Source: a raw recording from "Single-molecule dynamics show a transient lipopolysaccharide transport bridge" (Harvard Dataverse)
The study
The authors film single dye-labelled subunits (LptA, B, C, D or E) of the machine that carries LPS from the inner to the outer membrane, in bacteria inferred to be live Escherichia coli, under several genetic and drug conditions.

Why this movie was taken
It is one of many tracking recordings, an uninduced control (no arabinose) for cells carrying an arabinose-inducible LptC-LptA fusion. Yellow to white is labelled LptB, the cytoplasmic ATPase of the inner-membrane complex (identity inferred from strain number; tag and dye unknown). Blue is cell bodies from one inverted phase-contrast still taken about 21 s earlier and repeated in every frame, so it cannot show change and may be offset. TIRF lights only the cell side next to the coverslip. No stimulus is recorded. 150 frames, 0.10 s apart (0 to 15.2 s), start of a 41 s recording; 30.7 µm spot-rich crop, 0.080 µm per pixel. Smoothed, static background subtracted, fixed contrast with the brightest objects saturated, no bleach or drift correction. Spots can vanish by bleaching, blinking or leaving the lit zone; some may be dye on glass.

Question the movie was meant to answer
How do LptB spots behave over time without fusion induction, for comparison with induced cells?

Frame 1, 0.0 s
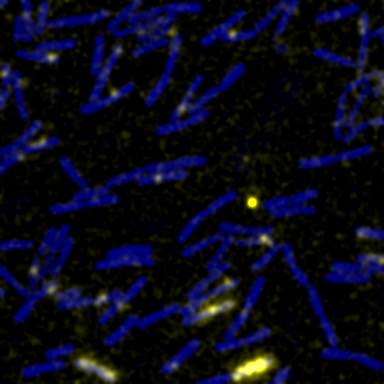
These rod-shaped bacteria, probably *E. coli*, must carry newly made LPS from the inner membrane, across the periplasm, to the outer membrane. In work elsewhere, a dimer of LptB burns ATP in the cytoplasm and drives LptF and LptG to extract LPS and pass it to LptC. LptA then forms a bridge to LptD and LptE in the outer membrane. An LptB in an unbridged complex should diffuse within the fluid inner membrane, whereas one in a bridged complex should be held nearly still by the outer membrane. LptB motion may therefore report indirectly on bridging, and these cells supply the baseline without induction of the LptC-LptA fusion.

At the start, many cells show one or a few discrete LptB spots, at mid-body or near a pole, while others show none above background. This sparse labelling suits following individual complexes, though a spot could hold more than one dye. A few cells instead glow along much of their length, perhaps from denser labelling or from dye retained in damaged cells. The intense round spot lying in a gap between cells is probably dye on glass. One frame cannot separate bridged from mobile LptB; that needs persistence and displacement over time.

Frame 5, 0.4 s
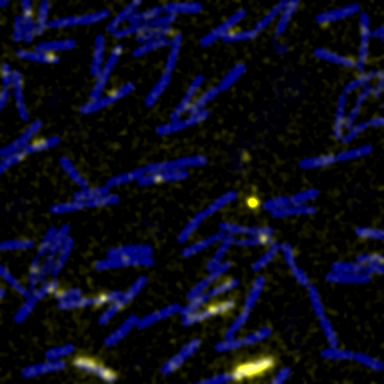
Several LptB complexes stay almost where they were for 0.4 s. The spots at mid-cell in one rod, near a pole in another and within a diffusely glowing cell keep their places to within roughly 0.1 µm. The probable dye particle between cells does not move either, so field drift is not hiding larger shifts. Freely diffusing inner-membrane complexes, at an assumed 0.05 µm²/s, would typically wander about 0.3 µm in this time. The steady spots are therefore probably slowed, perhaps by native bridges that need no fusion induction, although dye stuck to glass or a short slow stretch of diffusion could look the same.

Other LptB signal is less steady. Where neighbouring cell ends meet, a second spot beside a persistent one is clear at 0.1 and 0.3 s but nearly gone by 0.4 s, and a spot in a cell within another cluster fades after the first frame. Blinking, bleaching or diffusion could each explain this, so these losses do not show complexes coming apart.

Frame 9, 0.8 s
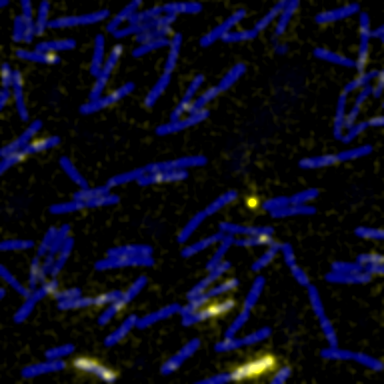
Some LptB complexes remain confined as the observation time doubles, which makes a brief slow stretch of free diffusion less likely. The near-pole spot, the spot where cell ends meet, the mid-cell spot and the one inside the glowing cell stay within about 0.1 µm of their 0.4 s positions, whereas the freely diffusing complex assumed earlier would typically wander about 0.4 µm over 0.8 s. Native bridges to the outer membrane could hold them without fusion induction, but immobile dye is not excluded.

The mid-cell spot looks brighter at 0.7 s and dimmer at 0.8 s, and a bright spot in a lower cluster also varies. Both changes are close to the frame-to-frame noise of such faint emitters, so neither shows LptB being lost. A faint spot off the cells does fade, so signal can disappear without any Lpt complex releasing its bridge. Within the brightest cell, the signal shifts toward one end by 0.8 s, perhaps through mobile LptB, but overlapping molecules and saturation prevent following any one.

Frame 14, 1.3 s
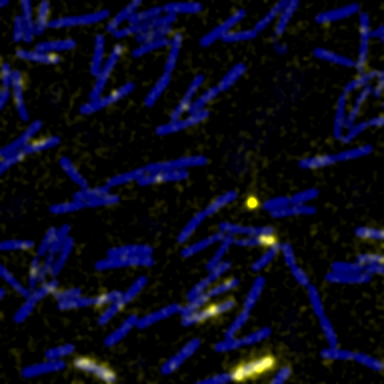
At least two LptB populations seem to share one cell: the glowing rod keeps its compact spot within about 0.1 µm, while the fainter signal around it redistributes. That signal lies mostly on one side of the spot through 1.0 s but extends along both sides by 1.2 to 1.3 s. A held LptB complex, perhaps bridged, among mobile LptB would explain this, although blinking molecules could contribute. In the brightest cell, the earlier shift toward one end does not last; signal gathers nearer the middle at 1.0 s, then appears at both ends by 1.3 s, which suggests exchange along the cell.

Where cell ends meet, a second spot reappears at 1.2 s and brightens by 1.3 s, roughly 0.6 µm from the persistent one, which has not moved. This second emitter may have blinked or diffused into the lit zone; its return shows that its earlier loss need not have been bleaching. The near-pole spot also holds its place, extending confinement to 1.3 s without fusion induction.

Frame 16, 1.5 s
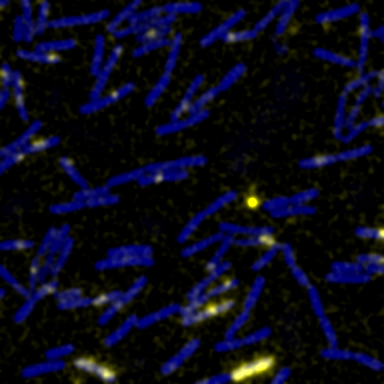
LptB signals keep appearing in new places within one or two frames, without a visible approach along the cell. Spots arise near one cell's pole, near a cell end in a V-shaped pair and in a cell at the field's edge by 1.4 s, and all three remain at 1.5 s. Molecules probably blinked on or entered the lit zone from the cell's far side; new LptB synthesis is an unlikely cause at this speed.

In the brightest cell, signal concentrated near both ends evens out along the rod by 1.5 s. At the assumed 0.05 µm²/s, a membrane complex wanders only about 0.2 µm in 0.2 s, so my earlier suggestion of exchange along this cell was too strong: blinking, noise, saturation or fast unassembled LptB in the cytoplasm fits better.

Confinement persists alongside this turnover: the near-pole spot and the glowing rod's compact spot stay put. Where cell ends meet, both emitters dim at 1.4 s and are poorly resolved by 1.5 s.

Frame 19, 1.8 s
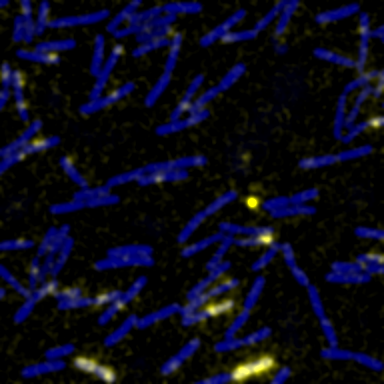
Brief appearances and longer confinement continue side by side among the LptB signals. In the cell at the field's edge, the spot that arrived by 1.4 s stays bright through 1.6 s, weakens at 1.7 s and is gone by 1.8 s. A molecule that bleached, blinked off, left the lit zone or moved past the edge of the view would look like this, and the loss says nothing about bridge release.

The glowing rod keeps signal at its compact spot, which weakens at 1.7 s and recovers in the same place by 1.8 s, while the surrounding signal shrinks to one half of the cell. This fits a held LptB among mobile or blinking ones. The near-pole spot also stays put.

Where cell ends meet, two emitters separate again at 1.7 s, about 0.6 µm apart. By 1.8 s the light forms one broad, brighter peak, with the second emitter only about 0.4 µm from the persistent one. This suggests a mobile LptB drawing closer to a held one that has not itself moved.

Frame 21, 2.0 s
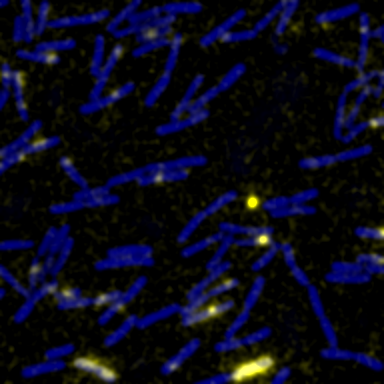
A mobile LptB appears to run onto a held one where cell ends meet. The broad peak becomes one compact spot by 2.0 s, and it is then clearly brighter than the persistent emitter alone. Two overlapping LptB molecules explain both the compact shape and the extra light, whereas loss of either one would have dimmed the site. The second emitter came from about 0.6 µm away in 0.3 s, more than the roughly 0.25 µm typical of a free complex at the assumed 0.05 µm²/s, so it is probably unbridged. Overlap doesn't show that it was captured.

The glowing rod keeps its compact spot in place through 2.0 s, while the surrounding signal leaves one half of the cell, lies around and beyond the spot at 1.9 s, and is faint and mostly in the other half by 2.0 s. Unassembled LptB moving through the cytoplasm, or blinking, would explain this better than complexes sliding past a held one.

A spot appears in a cell at the field's edge by 1.9 s and brightens, while another, in a V-shaped group, is lost. The near-pole spot remains.

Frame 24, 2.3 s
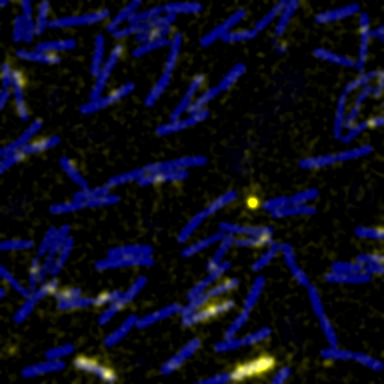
Where the cell ends meet, a mobile LptB probably passes a held one. The compact 2.0 s spot becomes elongated by 2.1 s, and the weaker end now lies on the opposite side from the second emitter seen at 1.7 s. It stays about 0.5 to 0.7 µm out through 2.3 s as it dims, while the persistent emitter keeps its place. The second molecule would have covered about 1.1 µm in 0.6 s. A free complex at the assumed 0.05 µm²/s would typically cover 0.35 µm, so it moves faster than I assumed, or a different molecule lit up on the far side.

A brief spot also appears off the cells beside the probable dye particle at 2.1 s, weakens at 2.2 s and is lost by 2.3 s. Probably loose or blinking dye, it shows that signal can come and go without any Lpt assembly.

In the glowing rod, the compact spot stays put while fainter signal again lies along both sides, extending the case for held LptB among mobile or blinking molecules. Spots in cells at the field's edge weaken mostly in place, which does not indicate bridge loss.

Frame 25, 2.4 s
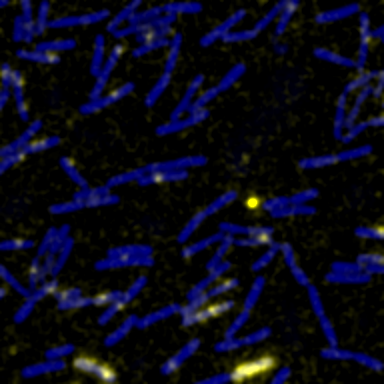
The LptB population shows no clear change of state over this single 0.1 s step. The glowing rod's compact spot stays within about 0.1 µm, while the fainter signal beside it becomes patchier. At the assumed 0.05 µm²/s, even a free membrane complex would typically wander only about 0.14 µm, so this step adds duration to the case for a held LptB but little discrimination.

Where the cell ends meet, the weaker tail fades and a compact peak remains in place at its single-emitter brightness. The passing LptB has therefore bleached, left the lit zone or moved out of sight, while the held one stays.

Elsewhere, a spot near a cell junction below that site and another in a cell at the field's edge are lost, while signal appears mid-cell in a separate rod and strengthens at a different edge cell. None shows a connecting path, so blinking, bleaching or passage through the lit zone remains more likely than bridges forming or breaking.

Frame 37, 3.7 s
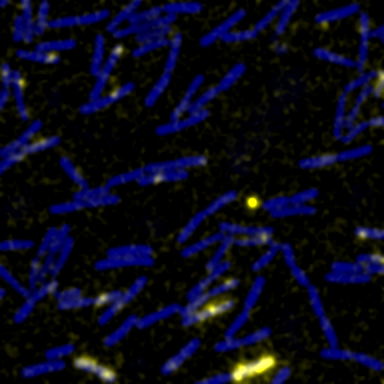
Two cells now suggest mobile LptB. In an edge cell, compact signal lies successively nearer the inward-facing pole at 2.4, 2.7 and 2.9 s, covering about 0.8 µm or more in 0.5 s. It then weakens and spreads from 3.1 to 3.5 s, and a spot appears near that pole at 3.7 s. A free membrane complex at the assumed 0.05 µm²/s would typically cover about 0.3 µm in 0.5 s, so this would be a faster LptB, perhaps outside a bridged complex. Several molecules blinking in turn could mimic the path, and the fading prevents linking the last spot to the first.

In a tilted rod, LptB that lingered near one pole is seen faintly farther along the cell at 3.0 s, then brightens near mid-cell by 3.5 s, about 0.8 µm away. That pace suits ordinary diffusion of a free inner-membrane complex.

Confinement also continues: the near-pole spot and the glowing rod's compact spot keep their places. After 3.7 s, free complexes would typically have wandered about 0.9 µm, which strengthens the case for held LptB without induction, although immobile dye remains possible.

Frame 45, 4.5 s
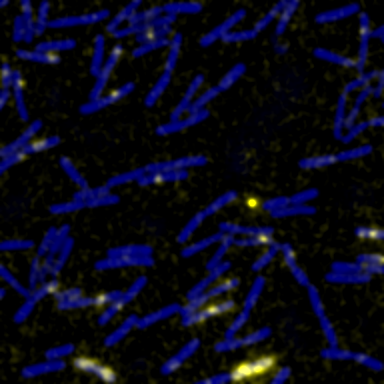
At least two LptB molecules now appear to share the edge cell I read as showing travel toward its inward-facing pole. A spot brightens near that pole by 4.2 s, and the signal elongates away from it at 4.4 s. By 4.5 s a stronger peak lies about 0.8 to 1.0 µm along the cell while a weaker one remains near the pole. One reading is that two LptB overlapped near the pole and one then moved off; molecules lighting in turn would look the same. The pair doesn't settle whether the earlier signal came from one fast LptB, since only one spot was visible then.

Held LptB persists. The glowing rod's compact spot dims for a single frame at 3.8 s and is back in place by the next. Where cell ends meet, a single peak varies in brightness with little displacement, as a slowed emitter would; native bridging or immobile dye could both explain it.

At the side of another cell, a spot flares at 4.1 to 4.2 s and is gone by 4.4 s. Such a brief stationary signal probably reflects blinking or bleaching, possibly of dye on glass, rather than bridge turnover.

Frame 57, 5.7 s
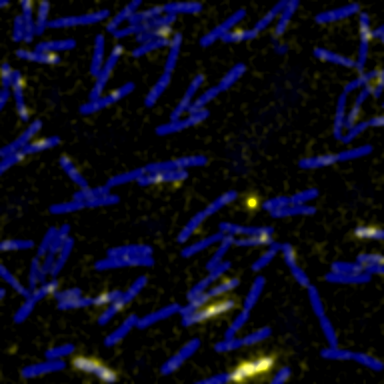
LptB continues to look divided between held and moving molecules, and a crowded cluster near the field's edge gives the best case yet for membrane diffusion. Its single spot wanders little until 4.8 s, dims for one frame at 4.9 s, then reappears and lies progressively farther across the cluster, about 1.1 µm from its start by 5.7 s. Frame-to-frame steps are mostly small, and its motion gives an apparent diffusion coefficient near 0.07 µm²/s. One LptB, free of a bridge, fits this path more simply than several molecules lighting in turn, though overlapping cells leave some doubt.

In a left-edge cell, another LptB appears near a pole at 4.8 s and drifts inward by about 0.5 µm by 5.7 s, so it too is mobile. By contrast, a spot in a chain of rods, present by 4.5 s, weakens and brightens again but keeps its place, as a slowed molecule would. The near-pole spot and the glowing rod's spot also hold, whereas free complexes would typically have wandered about 1 µm since the start. Native bridging remains plausible; stuck dye is not excluded.

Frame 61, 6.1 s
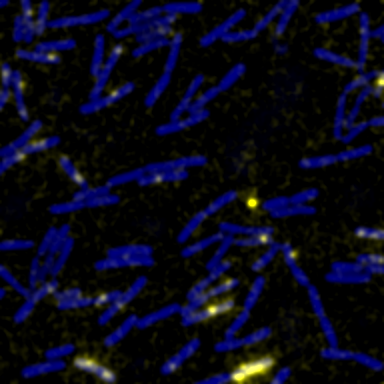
At least two LptB molecules now light the edge cell once read as showing fast travel. Both peaks are visible together from 5.7 to 6.0 s, roughly 0.7 to 1.0 µm apart; then the one farther from the inward-facing pole dims while the pole-side peak holds within about 0.1 µm. The pole-side LptB therefore looks slowed, while the fate of its neighbour is unclear. In the crowded cluster, the slow mover turns back slightly and fades over 5.8 to 6.0 s, so its path becomes hard to follow.

Held LptB continues where cell ends meet: one compact peak shifts only about 0.1 µm. The glowing rod's spot also keeps its place. Native bridges could slow both, though stuck dye remains possible.

In the tilted rod that carried a mobile LptB earlier, a spot arises about 2 µm from the pole by 5.9 s, and light returns at the pole itself by 6.1 s. The two are visible together, so at least two molecules share this cell. Blinking on or entering the lit zone is likelier than new complex assembly.

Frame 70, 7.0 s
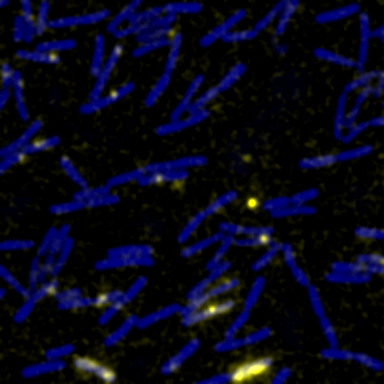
LptB light is lost in place from an edge cell while held molecules persist elsewhere. There, the pole-side peak mostly keeps within about 0.2 µm through 6.9 s, fading and partly recovering, then is gone by 7.0 s. A slowed LptB that bleached or blinked off would do this; bridge release is not shown.

The tilted rod shows a held and a mobile LptB together. A spot settles at one pole from 6.1 s and stays within about 0.1 µm, while the second, some 2 µm away, drifts toward the far end and is lost after 6.7 s. Two molecules in one cell therefore behave differently under the same imaging, which fits separate held and free states.

At the field's edge, a bright spot weakens by 6.4 s as signal rises in a cell about 3 µm away, peaks at 6.5 s and is lost by 6.7 s. Their overlap points to separate emitters, not one traveller.

The spot where cell ends meet holds place, and the glowing rod's spot dims at 6.5 to 6.6 s but returns in place by 6.7 s, so confinement without induction continues; native bridges or stuck dye remain possible.

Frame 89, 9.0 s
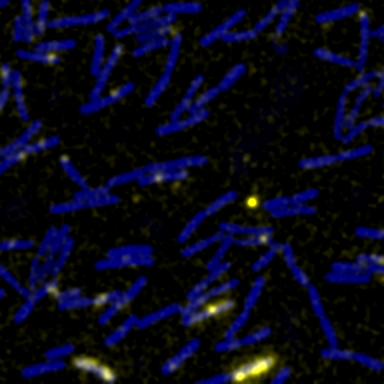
The clearest candidate yet for LptB leaving a held site appears in a left-edge rod. Two emitters there had kept about 0.65 µm apart since the start. From about 7.0 s the outer one's light shifts toward its neighbour; by 7.3 s they form one compact, brighter spot, and by 7.8 s only the neighbour's dimmer light remains. A held LptB that came loose, moved and was then lost would do this. Bleaching of the outer one while another molecule passed by would look similar, so bridge release is not shown.

In the rod beside the glowing one, a near-pole spot that had stayed put since 0.0 s goes dark in a single step at 8.5 s and is still dark at 9.0 s. No departing spot is seen, so blinking or bleaching is the simplest cause.

The glowing rod's compact spot and the spot where cell ends meet hold their places. Free complexes at the assumed 0.05 µm²/s would typically wander about 1.3 µm in 9 s, so native bridging without induction remains plausible, as does stuck dye. In the V-shaped pair, a spot flares about 2 µm from a steady one at 8.4 to 8.7 s, suggesting separate emitters.

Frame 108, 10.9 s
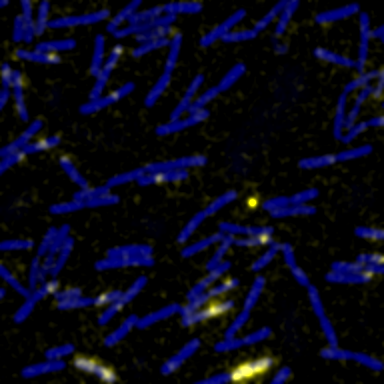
LptB at the field's edge gives the best candidate for capture so far. In a packed group of cells, a compact spot appears by 9.8 s, sits until 10.0 s, is midway at 10.1 s and lies about 0.7 µm away by 10.2 s at nearly the same brightness; it then holds within about 0.1 µm to 10.9 s. A free complex at the assumed 0.05 µm²/s would typically cover only 0.2 µm in that time, so a fast-moving LptB may have been slowed. Separate emitters in overlapping cells remain possible, and one event does not identify a bridge.

In the rod beside the glowing one, the near-pole spot returns at 9.4 s to exactly the site where it went dark at 8.5 s. A held LptB whose dye blinked for about 0.9 s explains this more simply than release and recapture.

Where cell ends meet, the spot brightens abruptly at 9.6 s and stays brighter, with no visible approach or displacement. A second LptB may have lit up beside the held one. The glowing rod's spot also persists, whereas a free complex would typically wander 1.5 µm in 10.9 s. Native bridging or stuck dye remain the candidates.

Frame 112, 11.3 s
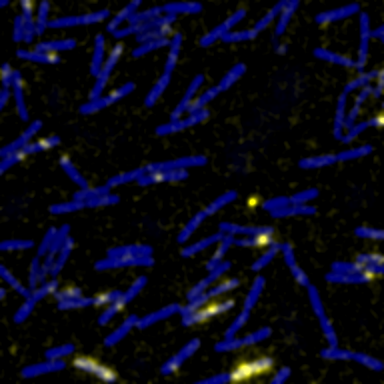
LptB at the cell-end junction stays confined while its signal rises further: the spot, already brighter since 9.6 s, gains light at 11.1 s and looks slightly elongated, then is compact and bright to 11.3 s, its centre shifting by no more than about 0.2 µm. A second LptB varying in brightness beside the held one would do this, as would one emitter recovering or moving deeper into the lit zone; more signal need not mean a new bridge.

In the rod beside the glowing one, the near-pole spot dims at 11.1 to 11.2 s within its usual noise but keeps its place, so the LptB there remains held.

In a lower cluster, a second spot appears about 1.2 µm from a steady one at 11.0 s, is clear at 11.1 and 11.2 s, and is fading by 11.3 s. Both are visible at once, so separate molecules fit better than one traveller. At the field's edge, a bright spot appears within one frame, too abruptly to identify as capture. The glowing rod's spot holds.

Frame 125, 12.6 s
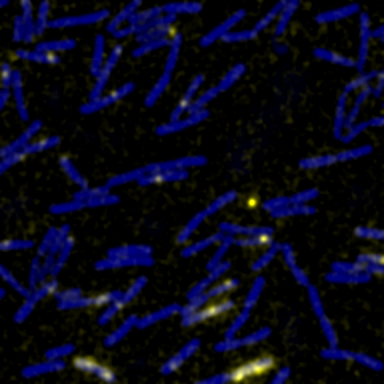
LptB in the packed edge group goes dark after an apparent hold of about 1.6 s. Its compact spot stays in place through 11.7 s and is gone by 12.0 s, followed by only faint or broad signal nearby. Bleaching or blinking would do this as readily as release from a bridge, so it doesn't confirm the possible capture I noted earlier.

One rod suggests mobile LptB: blurred signal, which has stayed within one of two end-to-end cells since the start, reaches the junction by 12.0 s, then lies about 1 µm back by 12.4 s without crossing. A membrane complex at the assumed 0.05 µm²/s would typically cover 0.3 µm, so fast unassembled LptB, or several blinking molecules, fits better.

Elsewhere, a spot in a V-shaped group strengthens from about 11.5 s and stays put to 12.6 s, close to where one was lost at about 2 s; a held LptB that blinked, or a second molecule using the same place, could explain it.

The cell-end spot falls back by 11.5 s to the level it reached after 9.6 s, moving only about 0.1 µm. It, the glowing rod's spot and the near-pole spot in the neighbouring rod remain confined without induction.

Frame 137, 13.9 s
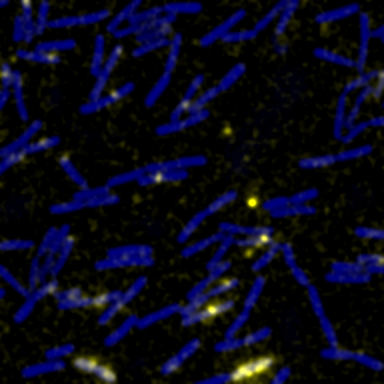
Stationary, single-molecule-like light now arises outside the bacteria, which weakens immobility on its own as evidence for bridged LptB. A spot appears between cells by 13.1 s, about 1.7 µm from the cell-end spot, and another in open space is clear by 13.3 s. Both hold within roughly 0.1 to 0.2 µm to 13.9 s. Each is probably dye or labelled debris on the glass, so spots that appear within a cell's outline and then stay need not be newly bridged complexes.

Held signal inside cells continues. The cell-end spot does not measurably move, and the glowing rod's compact spot stays in place with only small changes in brightness, while the signal around it thins. A free complex at the assumed 0.05 µm²/s would typically wander about 1.7 µm in 13.9 s. Stuck dye could explain some of these sites, but spots held since the start lie almost entirely within cells, so slowed LptB, perhaps through native bridges, is the likelier source of most.

In a packed edge group, a spot is present at 12.9 s and gone by 13.1 s; a blinking or fast-moving LptB would fit.

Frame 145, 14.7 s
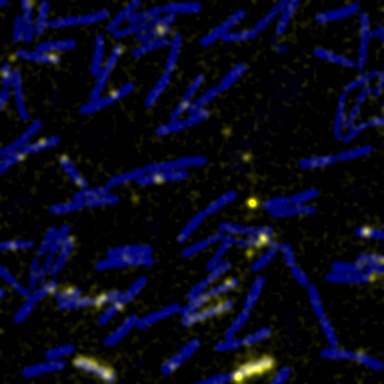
The glowing rod's longest-held LptB signal disappears while the fainter signal around it remains. Its compact spot stays in place through 14.3 s, is lost by 14.4 s and has not returned by 14.7 s, leaving patchy light along the cell. This abrupt loss suggests that one or a few emitters made the spot, and that other LptB supplies the surrounding signal. Bleaching or a longer blink is the simplest cause; release from a bridge is possible, but no departing spot is seen.

In the packed edge group, a spot at a cell end flares by 14.2 s, then dims almost in place. In a neighbouring edge cell, broad signal gives way to a compact, steady spot by 14.6 s. A slowing LptB or a newly lit one could cause that.

The cell-end spot stays confined without induction. Off-cell light also comes and goes: the open-space spot fades and another appears by 14.7 s, so background dye remains a concern.

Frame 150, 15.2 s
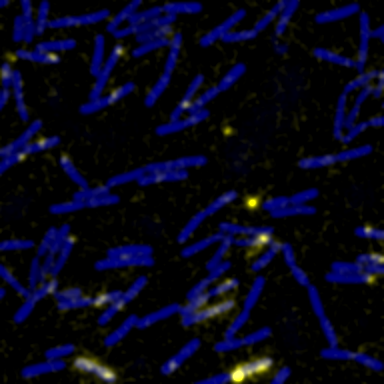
A long-held LptB signal is lost from another cell while other spots stay confined. The mid-cell spot, in place since 0.0 s, fades at 14.9 s and has not returned by 15.2 s. No departing spot is seen, so bleaching or blinking explains this more simply than release from a bridge. In the rod beside the glowing one, the near-pole spot dims at 14.9 s but is still detectable in place. The glowing rod's compact spot has still not returned, which favours bleaching but doesn't prove it.

The edge-cell spot I called steady spreads at 14.9 s, then is compact again within about 0.2 µm, so "captured" LptB would be too strong there. The open-space spot also recovers in place by 15.2 s, showing that off-cell dye can blink too.

The cell-end spot persists to 15.2 s, when a free complex at the assumed 0.05 µm²/s would typically have wandered 1.7 µm. Uninduced cells thus show held and mobile LptB together; whether native bridges hold the confined ones needs comparison with induced cells.

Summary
*E. coli* LptB probably works as the cytoplasmic ATPase dimer that, in work elsewhere, drives LptF and LptG to pass LPS through LptC and LptA to LptD and LptE. Outer-membrane proteins and LPS are immobile in *E. coli* [PMC11912417], so a bridge should nearly immobilise the inner-membrane complex, and LptB motion may report bridging indirectly. Here, held and mobile LptB coexist from 0 to 15.2 s. About 14 spots in cells keep their places, within roughly 0.05 µm, for nearly the whole time. Most shine steadily, and two are lost late: the glowing rod's compact spot at 14.4 s and the mid-cell spot at 14.9 s. Other LptB moves: a spot crosses about 1.1 µm of a crowded cluster at 4.8 to 5.7 s, and one appears to pass a held emitter at the cell-end site at 1.7 to 2.3 s. Single events resemble release (7.0 to 7.8 s) and capture (9.8 to 10.3 s), but separate emitters could mimic both. Spots outside cells from about 13 s show that stationary light need not be LptB. No LPS transport, bridge formation or bridge release is directly visible.

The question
The movie answers in part. Without fusion induction, many LptB spots stay confined for the whole 15 s while others wander, with apparent diffusion near 0.06 to 0.1 µm²/s in the clearest tracks. The cell-end and near-pole spots at 0.0, 4.5, 10.9 and 15.2 s show confinement best; the crowded cluster at 4.5 and 5.7 s shows movement. Almost all of the longest-held spots lie in cells, which cover under a third of the field, so dye on glass is an unlikely source of most. Native bridges could hold them, but other restraints exist: inner-membrane TonB is also confined, in a region about 0.27 µm in radius [PMC5147803]. Bleaching, overlap and crowding prevent a reliable mobile fraction or bridge lifetime. This movie has no induced cells, so it cannot show the effect of the fusion; two induced recordings of the set also contain both held and mobile spots.

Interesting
1. LptB light can return to exactly the same site. The near-pole spot in the rod beside the glowing one is steady to 8.4 s, dark from 8.5 to 9.3 s, then back in place from 9.4 s. One blinking, held LptB is the simplest reading. The recurrence is certain; its cause is fairly secure. Fixed cells would calibrate blinking, and a bridge-blocking mutant would test retention.

2. Labelling differs strongly between cells: a few glow along their length while most show sparse spots. Of two cells joined end to end, one carries diffuse light throughout and the other almost none. Uneven LptB expression, dye entry or membrane damage could cause this. The difference is clear; its cause is unknown. Tag-free cells and a viability stain would help.

3. In the brightest cell, signal lies along the rod early, but an intense focus forms near one end by about 8 s, weakens, and is seen there again at 15.2 s. LptB clustering, aggregation or bound dye are possible. I have low confidence in clustering, given saturation and one cell. Unsaturated imaging of the remaining recording and an inner-membrane marker would test it.

